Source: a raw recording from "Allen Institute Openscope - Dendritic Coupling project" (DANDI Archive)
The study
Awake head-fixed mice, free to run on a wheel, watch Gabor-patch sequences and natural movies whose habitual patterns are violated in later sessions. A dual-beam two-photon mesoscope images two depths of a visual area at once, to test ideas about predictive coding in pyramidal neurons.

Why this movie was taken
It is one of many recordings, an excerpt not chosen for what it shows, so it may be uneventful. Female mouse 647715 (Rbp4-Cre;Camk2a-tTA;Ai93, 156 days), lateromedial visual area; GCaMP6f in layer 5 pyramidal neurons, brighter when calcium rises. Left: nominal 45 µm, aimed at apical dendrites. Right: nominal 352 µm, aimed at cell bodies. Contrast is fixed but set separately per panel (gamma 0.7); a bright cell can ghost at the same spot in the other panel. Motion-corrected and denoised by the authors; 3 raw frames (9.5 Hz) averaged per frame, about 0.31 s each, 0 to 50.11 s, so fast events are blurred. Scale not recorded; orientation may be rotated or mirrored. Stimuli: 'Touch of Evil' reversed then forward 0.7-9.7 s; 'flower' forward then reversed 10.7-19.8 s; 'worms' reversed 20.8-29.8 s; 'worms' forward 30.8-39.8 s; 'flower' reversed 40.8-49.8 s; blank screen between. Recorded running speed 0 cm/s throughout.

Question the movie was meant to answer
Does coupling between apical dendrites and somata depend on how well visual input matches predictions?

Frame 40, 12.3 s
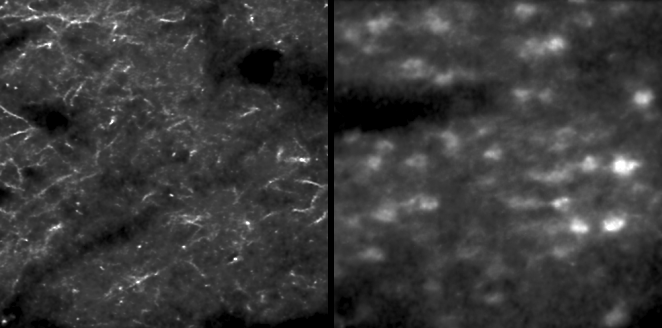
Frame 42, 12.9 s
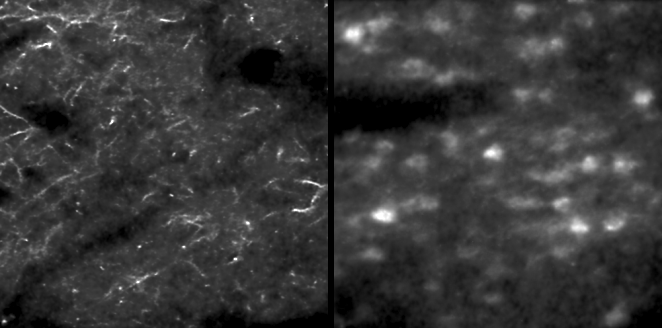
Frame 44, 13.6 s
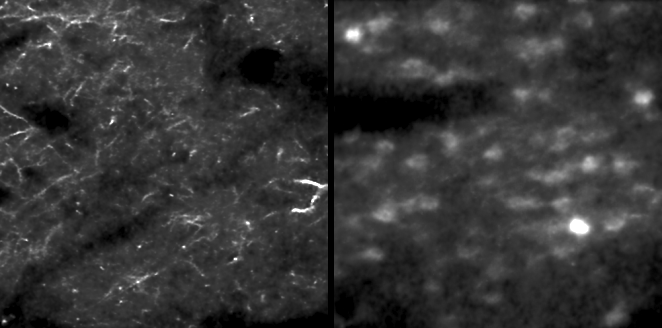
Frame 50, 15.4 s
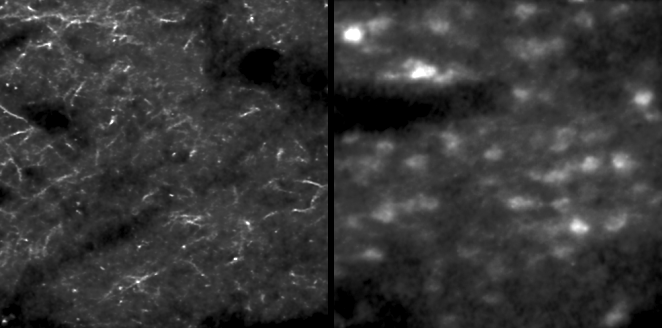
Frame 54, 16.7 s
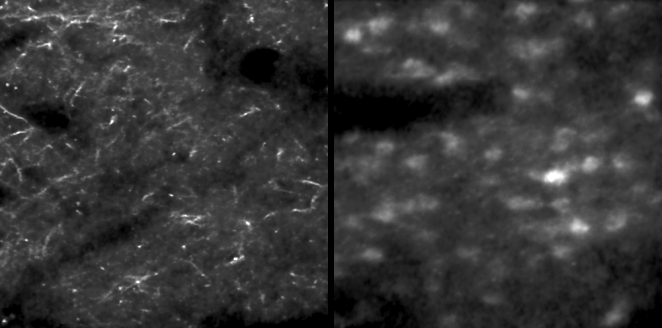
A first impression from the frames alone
A small cell sequence reverses its order when 'flower' runs backwards, with one tuft segment repeating alongside it. In forward 'flower' the triangular soma fires at 11.7-12.0 s, then the right-edge and top somata at 12.3-12.6 s. In reversed 'flower' the right-edge soma (47.9 s) and top soma (48.2-48.5 s) precede the triangular soma (48.8-49.2 s). This is what image-locked cells should do and argues against a fixed internal sequence. The notes also report the short lower-left tuft segment at 12.3 s and 47.9 s. A matched soma-tuft pair at the same image in both orders is the comparison the experiment needs. Right-edge and top somata do not swap strictly with each other, so the mirror order rests mainly on the triangular cell.

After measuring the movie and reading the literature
A few cells follow film images both ways
Three neurons in a mouse's visual cortex fired near the same images of a short film played forwards and backwards, so one cell's place in the order flipped, but only one of the three clearly did so again three days later; one of the others lit up together with a distant dendrite branch that may be its own.

Neurons that follow the picture should change their order when a film is reversed; an internal sequence should not. Three somata do follow the picture in the main movie. Forwards, the triangular soma fired first (11.7-12.0 s), then the right-edge and top somata (12.3-12.6 s). In reverse the right-edge and top somata came first (47.9-48.5 s) and the triangular at 48.85 s. Motion, global brightness and same-spot ghosting do not explain this.

The evidence against a wider claim comes first. Four of 17 active ROIs returned at the mirrored time (chance 0.3, maximum 2), but all sit on the named somata, and 0 of 13 others returned. The only other recording of this field with reversed 'flower', three days later, fails the population test: its mirror correlation came from the junction of adjacent clips and disappears in the first half of the film (-0.02) and for onsets. There 1 of 3 named somata clearly repeated, the top one. The triangular cell was weak and fired more strongly at other images; the right-edge cell skipped the forward film. An earlier forward recording adds little. 'Worms' in the main movie shows no mirror, and other mice cannot test these cells.

Some image locking remains. Between sessions, where no junction exists, same-direction responses correlate at 0.30 and 0.33, and main forward against later reversed at 0.26, or 0.13 without the named cells. This resembles PMC8397750, where movie responses keep their time but not their strength.

The soma-tuft pairing is the firmer part, but not in the form first proposed. The lower-left segment and right-edge soma rank first for each other in both sessions. In the later session the segment was silent in both 'flower' showings yet fired with the soma in 'worms', so it follows the soma and not one image. All 3 segment events met the largest soma events; 3 of 6 soma events, the smaller, lacked it. PMC6974354 reports this asymmetry. That the two belong to one cell is inferred: no trunk is seen, the offset spans most of the field, and a common tilt rests on one other pair with joint events in both sessions.

Could the processing produce it? Averaging three frames into 0.31 s bins blurs order within a bin, so right-edge versus top and soma versus segment cannot be ordered; clipped pixels cap peak sizes. Neither creates a gap of 36 s between events. Denoising across cells was not testable from the excerpt, which holds one showing per direction, so reliability is unmeasured.

Cause, trunk continuity and any effect of prediction on coupling are untested. No paper on this dataset was found. I judge it an ordinary, small example of known behaviour.

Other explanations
Chance among selected cells: the main-movie effect vanishes without the three named somata (0 of 13), but 4 of 17 against a null maximum of 2 and the top soma's repeat speak against pure chance. About 15% for the set.
Fixed internal sequence started by film onset: predicts the same delay in both directions. Same-order correlation is 0.02 in the main movie, and the named cells fire 1-2 s into the forward film but 7-8 s into the reversed one. Under 5%.
Segment and right-edge soma are different neurons with shared input: about 30%. The soma and segment answering together to two films weakens this. The top soma with the right-hand dendrite (158,303), r 0.54/0.53 at a different offset, may be such a shared-input pair.
Crosstalk ghost: needs the same position; under 1% for this pair.
Motion, flash or running: shifts at most 0.2 px, no global flash, speed zero. Pupil and whisking were not available, so arousal is untested. Under 5%.
Playback direction changes the coupling: not testable at this n. Main: 1 of 1 forward large event and 1 of 1 reversed carry the segment. rec_15984652: 0 of 2 reversed soma events carry it, but they are smaller (53 and 81 against 221 raw units in 'worms').

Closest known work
PMC6974354 (opened, passages), nearest for the pair: soma, trunk and tuft of V1 layer 5 neurons. Almost all tuft events are seen in the soma; about 40% of somatic events, mainly small, attenuate towards the tuft, regardless of visual stimulation or locomotion. Same: the segment appears only with large soma events. Differs: LM, playback direction, partner inferred rather than traced.
PMC8397750 (opened, passages), nearest for timing: V1 responses to a repeated natural movie are episodes precise in time, unstable in gain over weeks. Same: timing recurs, strength varies. Differs: no reversed playback in the passages read.
PMC10860604 (opened, passages): somata and distal dendrites with Gabor and visual-flow violations, not simultaneous.
PMC8295255 (opened, passages): rat V1, LM, LI with movies; phase-scrambled controls, no reversal found.
PMC12975128 (opened): no match for reversed playback.
PMC10192216 (not opened): related dataset.
Left as new: only the specific instance, reversed film in LM layer 5 with one inferred soma-tuft pair.

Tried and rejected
My first reading of rec_15984652 as an independent population mirror (0.21) is withdrawn: forward and reversed clips were back to back, so slow activity around the junction mirrors itself; first half -0.02, onsets -0.01. In the main movie the clips are about 20 s apart and onsets still give 0.28 (0.01 without named cells).
rec_15984488: 5 of 60 cells exceed z 4 in the predicted window, against 0-10 in other windows; its z 4-5 responses are weak support.
Other mice: rec_15984294 (20 ROIs) no forward repeat (0.00) and no mirror; rec_15983858 (117 ROIs, forward only) same-order 0.04, 0.20, 0.08, two of three significant.
'Worms' forward versus reversed, main movie: no mirror (-0.02), onsets 0.02.
Second half of the forward-then-reversed clip fitted neither a palindrome (-0.07) nor a jump to the end (0.01), so the triangular cell's 17.65 s event is unassigned.
Most strong soma-tuft correlations of one session failed in the other; 18 of 86 x 195 pairs exceed 0.4 in both (shifted null mean 0.3, maximum 5), including duplicates of the same somata. The common-offset window was chosen after seeing the data: 8 of 8 pairs above 0.6 fall in it (4% of all pairs do), but they are only 3 somata.
One script failed and was rerun.

